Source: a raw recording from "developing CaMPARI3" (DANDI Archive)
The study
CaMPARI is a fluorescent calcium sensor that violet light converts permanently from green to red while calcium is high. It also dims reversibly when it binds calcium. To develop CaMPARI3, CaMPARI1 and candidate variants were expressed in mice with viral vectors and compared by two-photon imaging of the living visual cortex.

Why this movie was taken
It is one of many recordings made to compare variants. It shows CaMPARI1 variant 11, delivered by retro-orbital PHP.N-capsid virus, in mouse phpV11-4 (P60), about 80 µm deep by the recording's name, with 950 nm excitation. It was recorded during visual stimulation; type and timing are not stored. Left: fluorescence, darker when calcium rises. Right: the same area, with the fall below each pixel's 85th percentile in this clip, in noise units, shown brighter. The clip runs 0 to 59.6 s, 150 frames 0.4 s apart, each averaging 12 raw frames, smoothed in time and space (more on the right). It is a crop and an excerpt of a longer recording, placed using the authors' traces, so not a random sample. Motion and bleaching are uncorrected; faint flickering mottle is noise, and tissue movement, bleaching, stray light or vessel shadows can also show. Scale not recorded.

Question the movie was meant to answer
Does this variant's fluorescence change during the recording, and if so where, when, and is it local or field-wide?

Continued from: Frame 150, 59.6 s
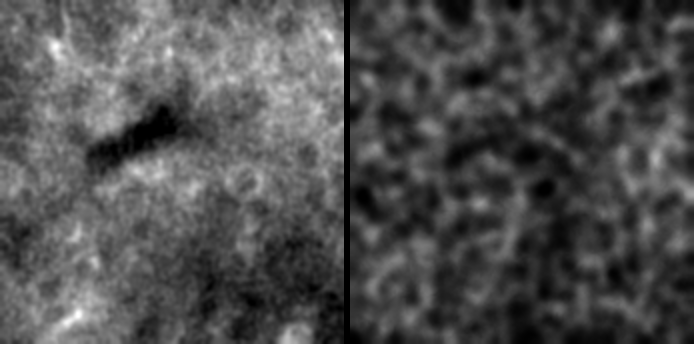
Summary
Neurons and their processes express CaMPARI1 variant 11, probably in layer 1. Calcium entering through voltage-gated channels and NMDA receptors lets calmodulin bind its partner peptide and dim the sensor; clearance and release from the sensor let it brighten again.

One ring-shaped probable cell body, right of and below the vessel, dimmed three times over the same soma-sized area: about 20% below its surroundings at 25.2–25.6 s, 8% at 36.8 s and 11% at 47.2 s. Each event recovered within about 3 s. A smaller structure beside the vessel's upper end dimmed by 5–7% at 20.4–20.8 s, 45.2–45.6 s and 47.6 s. A weaker patch beside the bright lower process dimmed near 10 s.

The neuropil also dimmed as a whole, by 1–5%, with low points near 4.8, 12.4, 20.4, 31, 38, 45–47 and 51 s, and again from 55.6 s without recovery by the end. These episodes ride on a slow, lasting loss of about 5–6%, so the later fall maps look fuller than the episodes themselves are. Tissue structures stayed in place, within a small fraction of the ring's width, so movement explains little of this.

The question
Largely answered. Fluorescence changes both locally and field-wide. The local evidence is strong: the same soma at 25.2, 36.8 and 47.2 s, with recovery and a much smaller change around it, supported by the site beside the vessel at 20.4 and 45.2 s. Field-wide dimming is real and partly reversible; its largest single fall is at 12.4 s. Reversal rules out bleaching for the parts that recovered, but not for the slow decline. Shared neuropil calcium is plausible, since neuropil signals in mouse visual cortex are coherent over at least 200 µm in other work [PMC5519560], but a change in excitation light would look similar. Without stimulus timing, no change can be called visually evoked, and one selected clip cannot rank this variant.

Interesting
1. The ring-shaped cell dimmed at intervals of about 11 s, the first time with little change around it. This could be sparse spiking in a layer 1 interneuron. I am confident that the same cell responded three times; its type is a guess. Interneuron labelling with simultaneous cell-attached recording would test it.

2. The steeper shared falls began near 4, 11, 20, 36 and 44 s, with a gentler one near 28 s: roughly 8 s apart, then less regular. Some other recordings of this dataset also fluctuate near this period. A repeating stimulus, arousal or light fluctuation could pace them. Confidence in the period is moderate and in its cause low. Stimulus timestamps, pupil and running records, and a calcium-insensitive reference fluorophore would separate these.

3. The structure beside the vessel dimmed about 2 s before the ring cell's third event and again during it, and about 5 s before its first, but showed no clear dimming with the second. It may belong to another cell sharing some input. Confidence is low. Sparse labelling that traces both structures, with longer recordings, would test it.

